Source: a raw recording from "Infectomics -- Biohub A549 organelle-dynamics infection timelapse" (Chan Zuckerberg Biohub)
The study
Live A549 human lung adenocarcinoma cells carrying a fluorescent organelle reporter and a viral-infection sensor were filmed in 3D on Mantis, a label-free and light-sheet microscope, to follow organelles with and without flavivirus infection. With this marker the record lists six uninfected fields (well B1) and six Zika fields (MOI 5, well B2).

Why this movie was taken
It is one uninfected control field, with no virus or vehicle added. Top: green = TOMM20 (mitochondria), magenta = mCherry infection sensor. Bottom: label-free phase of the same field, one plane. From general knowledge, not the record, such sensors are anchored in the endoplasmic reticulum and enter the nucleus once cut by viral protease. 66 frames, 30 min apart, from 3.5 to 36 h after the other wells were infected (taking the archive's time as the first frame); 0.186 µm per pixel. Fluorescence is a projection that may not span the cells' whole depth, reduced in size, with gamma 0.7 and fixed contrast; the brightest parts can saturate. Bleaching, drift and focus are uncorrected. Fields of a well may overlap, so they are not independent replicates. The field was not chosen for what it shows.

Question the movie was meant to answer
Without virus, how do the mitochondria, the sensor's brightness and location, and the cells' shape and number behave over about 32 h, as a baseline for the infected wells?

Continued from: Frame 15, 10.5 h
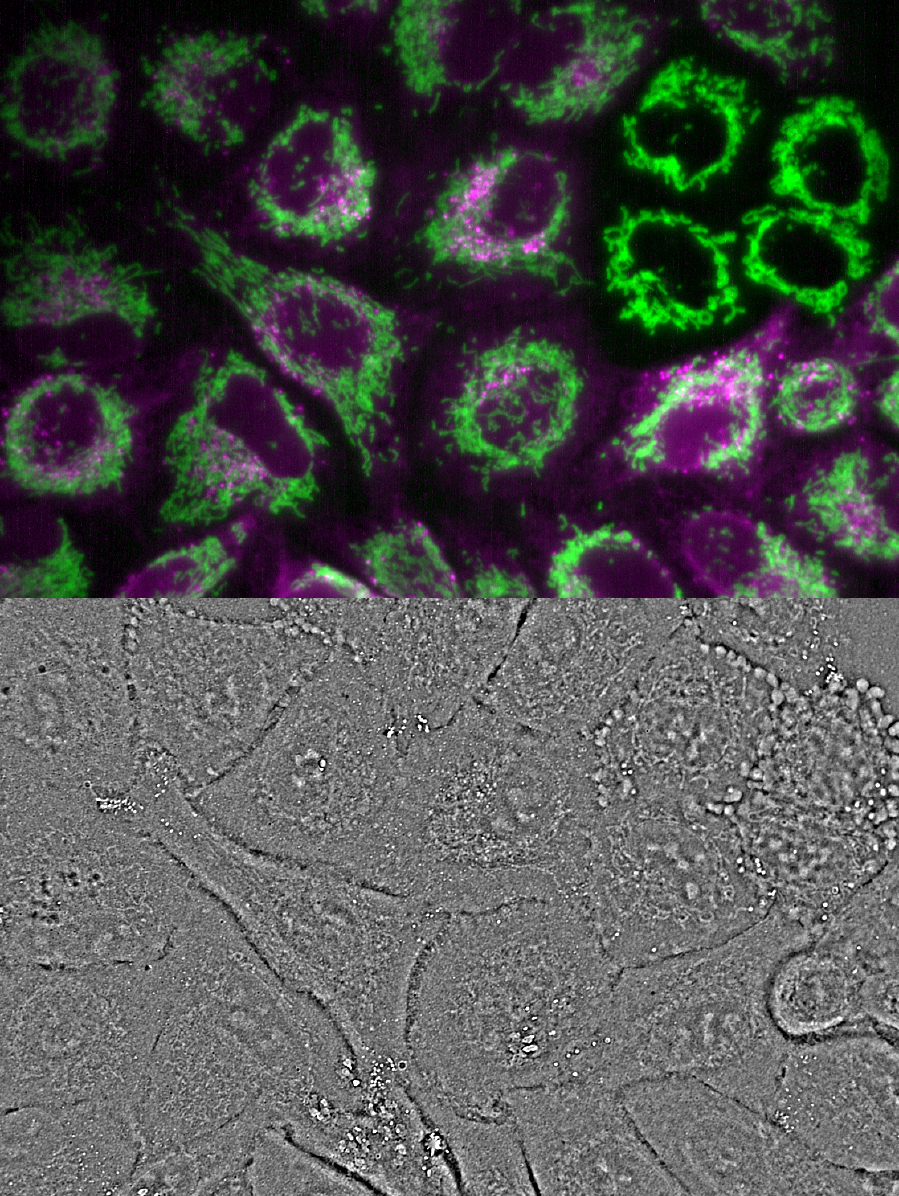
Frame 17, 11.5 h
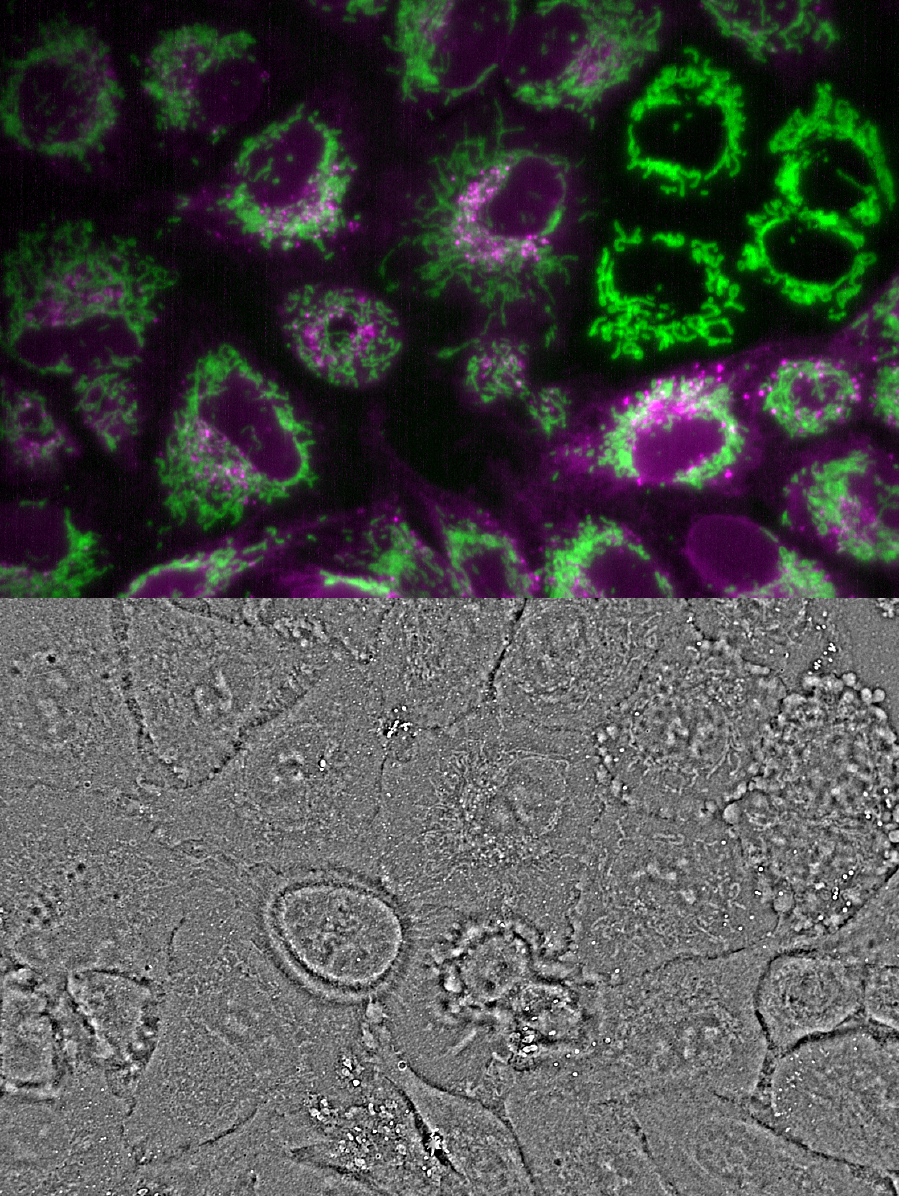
Three sensor-positive cells enter mitosis almost together, ending the lull. A cell near the edge of the field, ringed by mitochondria at 10.5 h, draws in to a sharp-edged but still angular shape with scattered mitochondria by 11.0 h and is two blebbed daughters by 11.5 h, so organelle dispersal and division can precede full rounding. The central cell also rounds by 11.0 h, its mitochondria scattering as short pieces, then becomes two joined, heavily blebbed lobes. This is probably cytokinesis, with cortical contraction driving the blebs; the lobes look unequal, but the projection may miss part of one. The spindle-shaped cell, still elongated at 11.0 h, pulls into a smooth oval with retraction fibres and exchanges its aligned threads for short mitochondria, so it is probably in mitosis. None of these cells shows a distinct nucleus outlined by sensor, again fitting envelope breakdown.

As the central cell withdraws, its neighbour sends long mitochondrial threads outward, perhaps because it spreads into the freed space. The long-compact cell and its partner now meet along a broader contact and its outline is slightly softer, but it stays small, so it has at most begun to spread.

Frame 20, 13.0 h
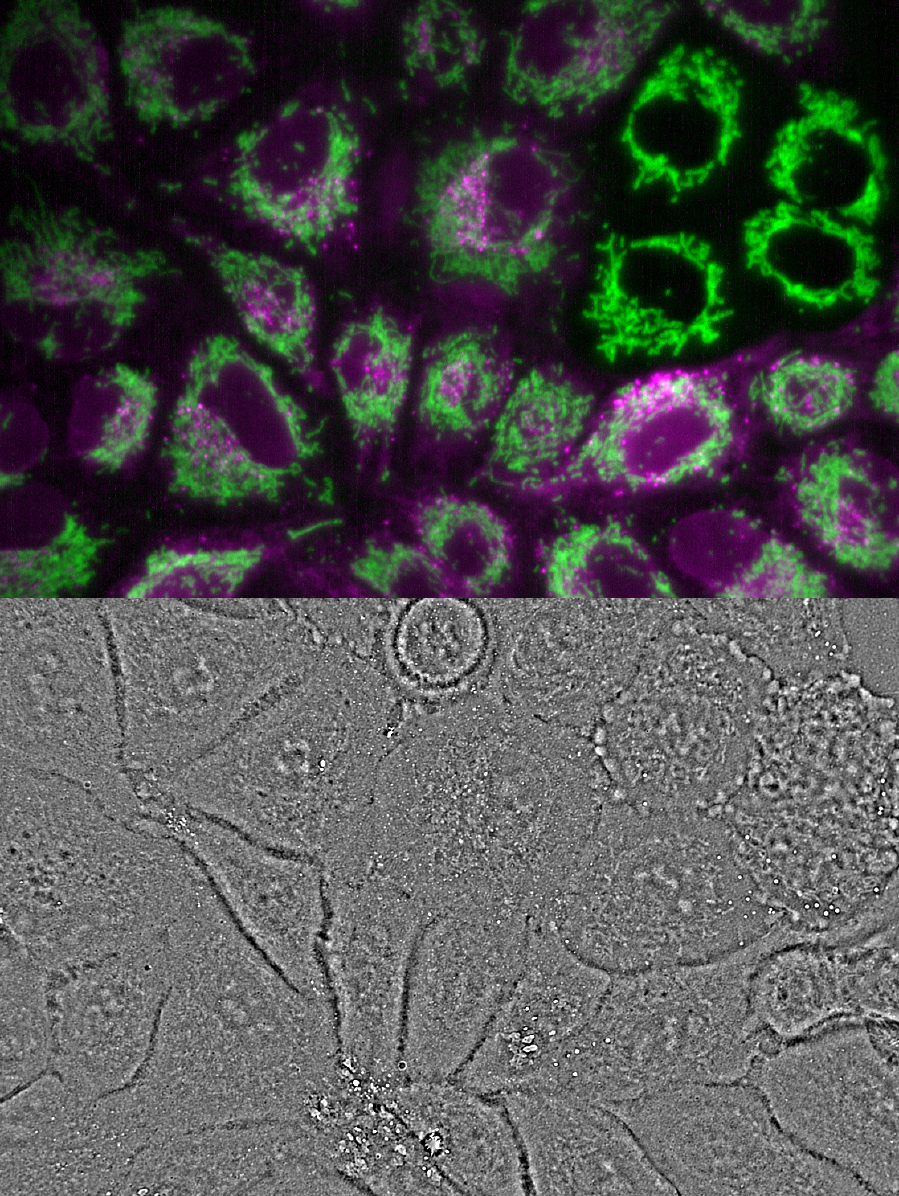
The mitoses begun in the last interval finish and the sheet absorbs the new cells. By 12.0 h the spindle-shaped cell has divided, confirming mitosis, and the central cell's lobes have become two smooth, more similar daughters, so their earlier inequality was probably a sampling effect. Their blebs vanish within half an hour, so exit blebbing here can be brief, unlike the coarse surface still seen on one TOMM20-bright pair. All four daughters spread into wedges side by side by 13.0 h, as short mitochondria lengthen into denser tubular networks.

The daughters at the field's edge regain smooth nuclei by 12.0 h, within half an hour of being seen as two cells. Each nucleus is dimmer than the cytoplasm beside it and bounded by a brighter rim, so sensor in the re-formed envelope, re-import, or both could give this picture without virus. The four central daughters show it unevenly; mitochondria and puncta overlying their nuclei may hide it.

Another sensor-positive cell, still spread at 12.5 h, is a smooth sphere with scattered short mitochondria at 13.0 h, probably entering mitosis. The long-compact cell remains small and sharply bounded.

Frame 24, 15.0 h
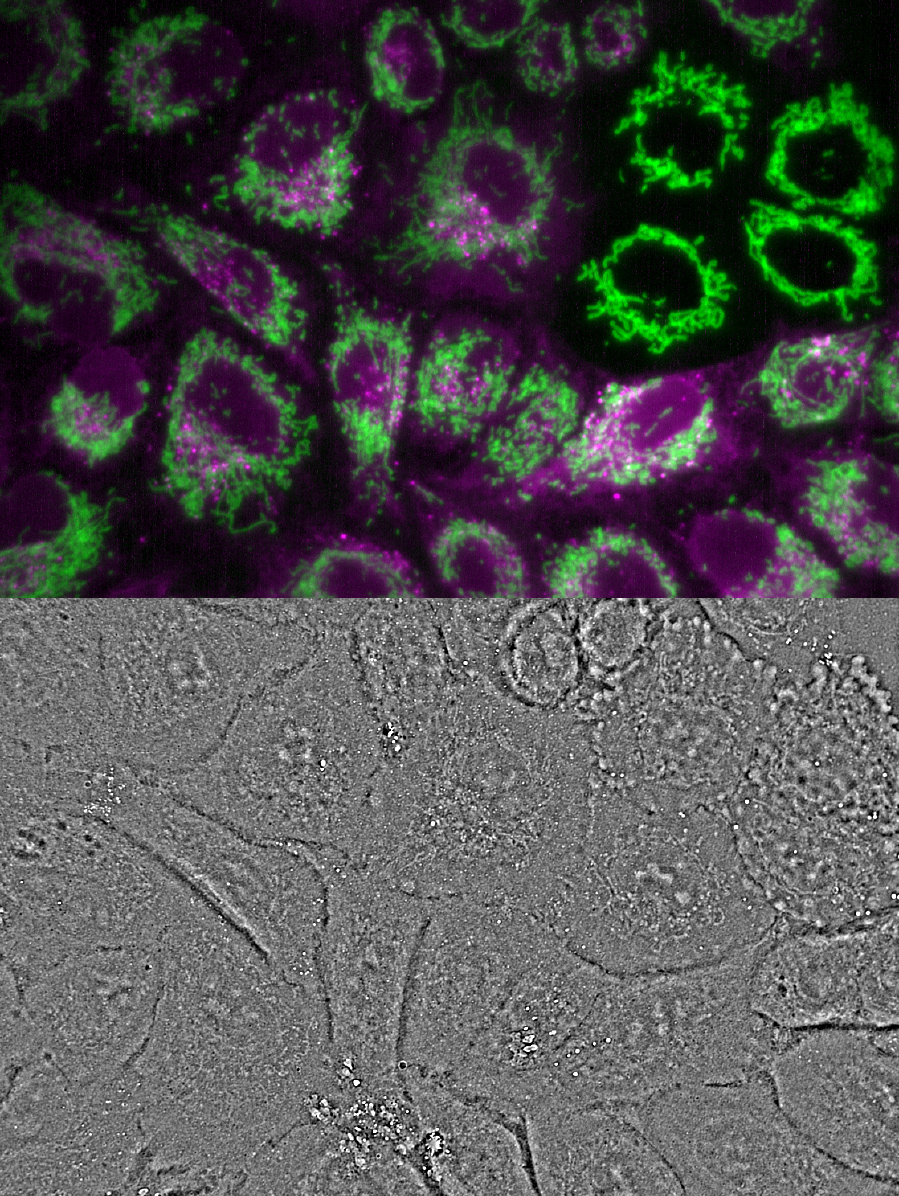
Division continues near the upper edge of the field. The cell that had rounded at 13.0 h is two daughters by 13.5 h, confirming mitosis, and they flatten by 14.0 h. The daughter fully in view has a smooth, faintly rimmed nucleus by about 14.5 h, beside tightly gathered puncta, again fitting envelope reassembly after division. Its neighbour, still spread at 14.0 h, is a smooth oval at 14.5 h and two compact daughters at 15.0 h, so rounding and cleavage together take about an hour or less.

The long-compact cell is now spreading: its mitochondrial ring opens into longer threads and its outline becomes angular against its neighbours. The central daughters stay wedge-shaped with dense mitochondria, and one lengthens as its mitochondria extend toward its ends.

In the blebbed TOMM20-bright pair, one cell's surface is smoothing while large blebs persist along the margin, so the cortical disturbance is probably easing about nine hours after division. The strongest nuclear sensor signal persists without virus.

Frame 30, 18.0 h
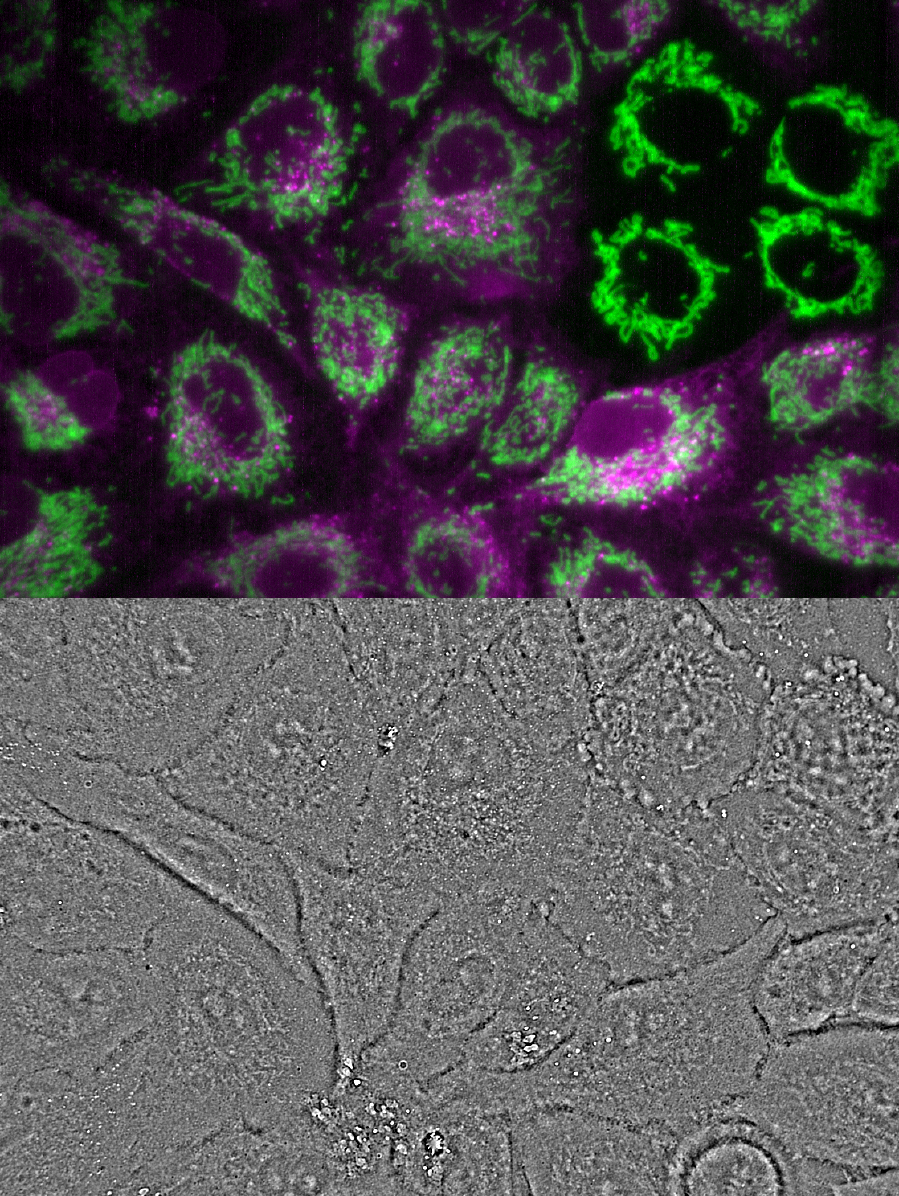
The sheet mostly reorganises in interphase, with one probable new mitosis. The last upper-edge daughters lose their compact outlines by about 15.5 to 16.0 h and spread. At the lower edge, a cell with a sensor-filled nucleus is still flat at 17.5 h but a sharp sphere at 18.0 h. It now shows only scattered puncta and mitochondria and no distinct nucleus, again consistent with envelope breakdown.

The cell with the strongest nuclear sensor gathers its mitochondria and puncta into a dense crescent on one side of its nucleus, and the large cell above becomes similarly polarised. Both probably reflect transport toward a juxtanuclear centrosome; nuclear sensor persists. One central wedge-shaped daughter draws its mitochondria back from its narrow end after 17.0 h into a compact oval, while phase still shows a tapered body.

Among the TOMM20-bright cells, one smooths further, but another's surface becomes coarser, so the blebbing is shifting between cells rather than simply easing as I suggested. All four retain looped tubules.

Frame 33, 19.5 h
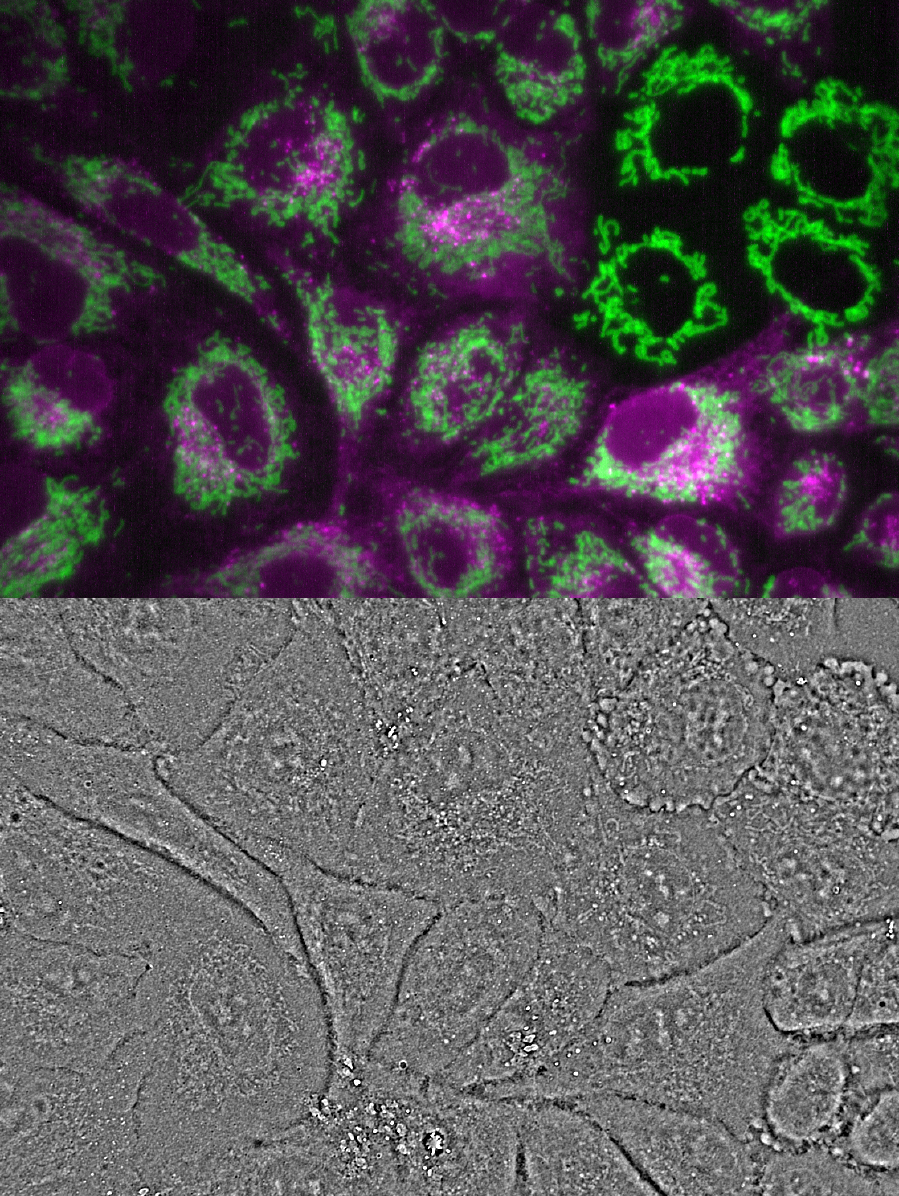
Two lower-edge cells divide in quick succession, again without disturbing their neighbours. The sphere seen at 18.0 h is already compact daughters at 18.5 h, confirming mitosis. By 19.5 h they have flattened, and sensor-filled nuclei are visible again, matching the earlier re-import within about an hour.

The cell beside them is still flat at 18.5 h, a sharp sphere at 19.0 h and two small daughters at 19.5 h. At 19.0 h its mitochondria and sensor puncta surround a dark central gap that is probably the region occupied by chromosomes and spindle. In one newborn daughter, puncta cluster tightly among the mitochondria, and neither daughter yet has a clear sensor-filled nucleus.

The central wedge-shaped daughter sends mitochondria back into its narrow ends, so its earlier retraction was reversible redistribution. The strongest nuclear signal and its organelle crescent persist. Two TOMM20-bright cells remain heavily blebbed, yet all four keep looped tubules, arguing against imminent death.

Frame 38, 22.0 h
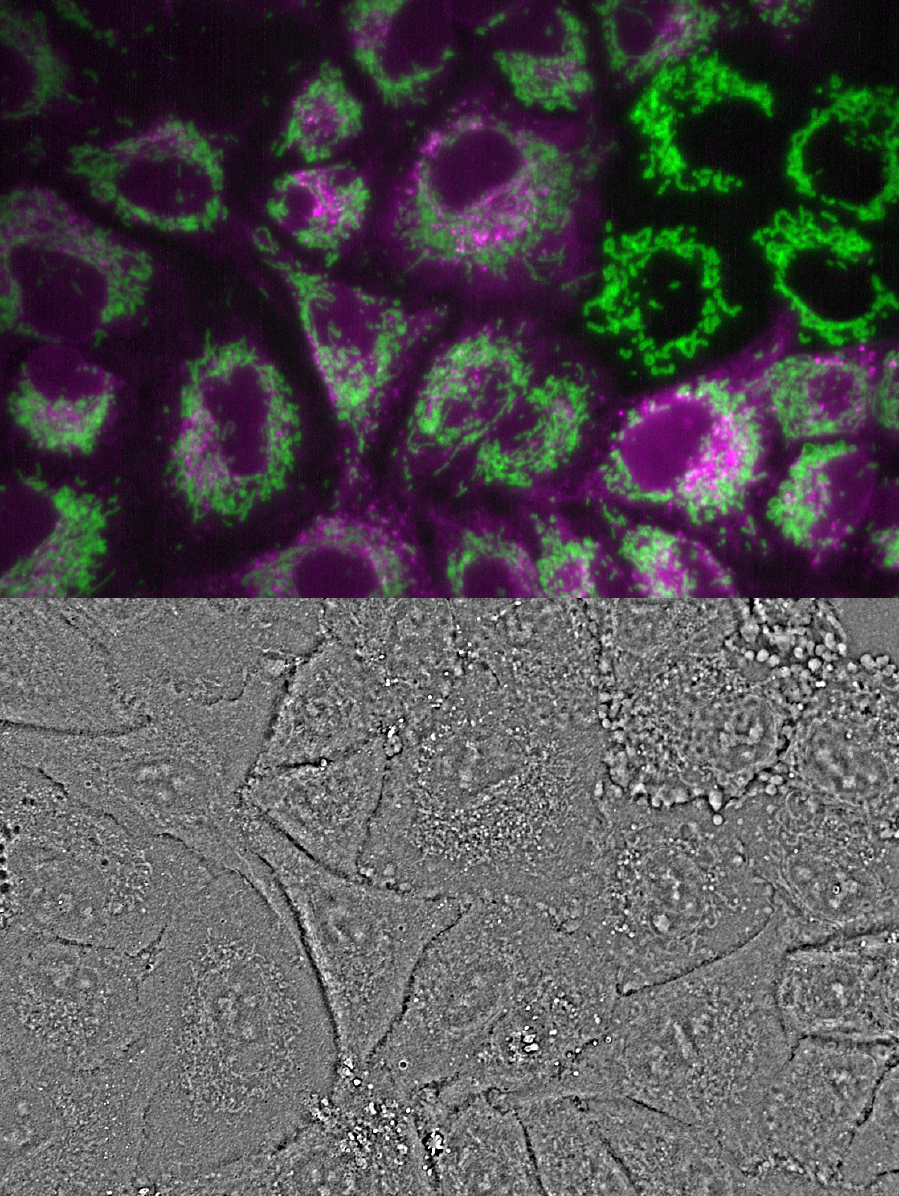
Division spreads through the sheet, with three cells dividing in this interval. A third lower-edge cell, flat at 19.5 h, is a rounded dome with scattered mitochondria at 20.0 h and a compact daughter with gathered puncta at 20.5 h; the field's edge hides its sister. In the middle of the sheet, the sensor-positive cell beside the large polarised one loses its juxtanuclear puncta cluster and distinct nucleus by 20.5 h, while its edges sharpen but stay angular. It is a sphere with scattered mitochondria and puncta at 21.0 h and two daughters at 21.5 h, so organelle dispersal precedes full rounding. By 22.0 h they are wedges, the lower with tightly regathered puncta. As it withdraws, its elongated neighbour broadens and its aligned mitochondria become a ring around the nucleus, probably because it spreads into freed space. Above the TOMM20-bright group, a cell half outside the field rounds with retraction fibres at 21.5 h and is coarsely blebbed at 22.0 h, probably in mitotic exit.

The lower-edge newborn regains a distinct nucleus by about 20.5 h, and its mitochondria later form a crescent beside it. A nucleus also becomes visible in the central wedge-shaped daughter, supporting earlier masking by overlying organelles.

In the TOMM20-bright cells, linked loops begin to give way to more separate short, curled pieces, so fission may be gaining; one cell smooths while its neighbour's margin still blebs.

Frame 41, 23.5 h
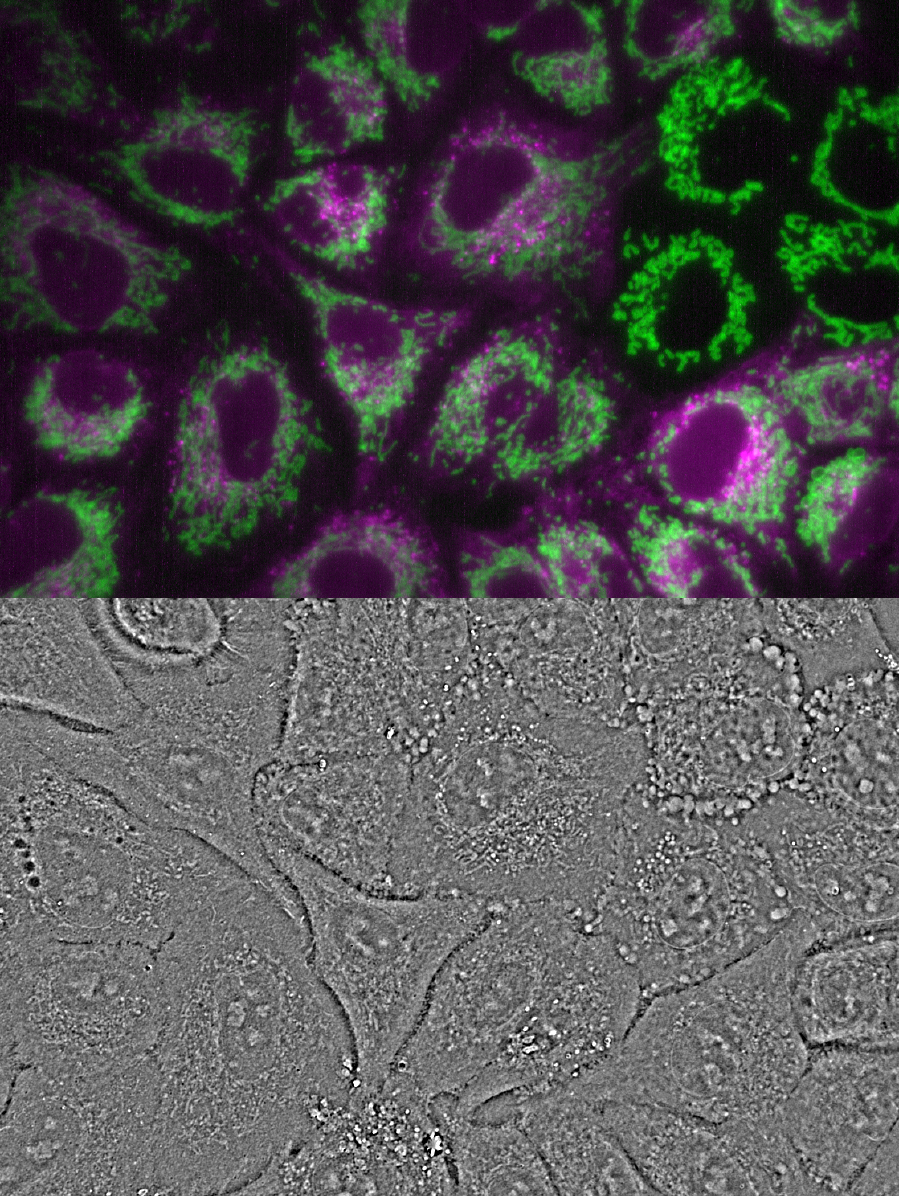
The middle-of-sheet daughters complete their return to interphase while another cell probably enters mitosis. The upper daughter spreads and shows a broad sensor-filled nucleus by 23.5 h, again fitting re-import after division. The lower keeps its puncta tightly gathered beside the nucleus, probably near the centrosome. At the top edge, a cell still flat at 23.0 h is a smooth, sharply bounded oval with retraction fibres at 23.5 h; division is not yet visible.

The large polarised cell loosens its organelle crescent: puncta scatter from 23.0 h and mitochondrial threads fan out toward the TOMM20-bright group, probably through microtubule transport. Its polarity is therefore adjustable, like the central daughter's.

The TOMM20-bright cells keep short, curled mitochondria around clear nuclei, so the shift away from linked loops persists; two remain blebbed. The strongest nuclear sensor looks slightly dimmer, but many nuclei become sharper and less overlain together, so a change in sampled depth, or bleaching, could explain it.

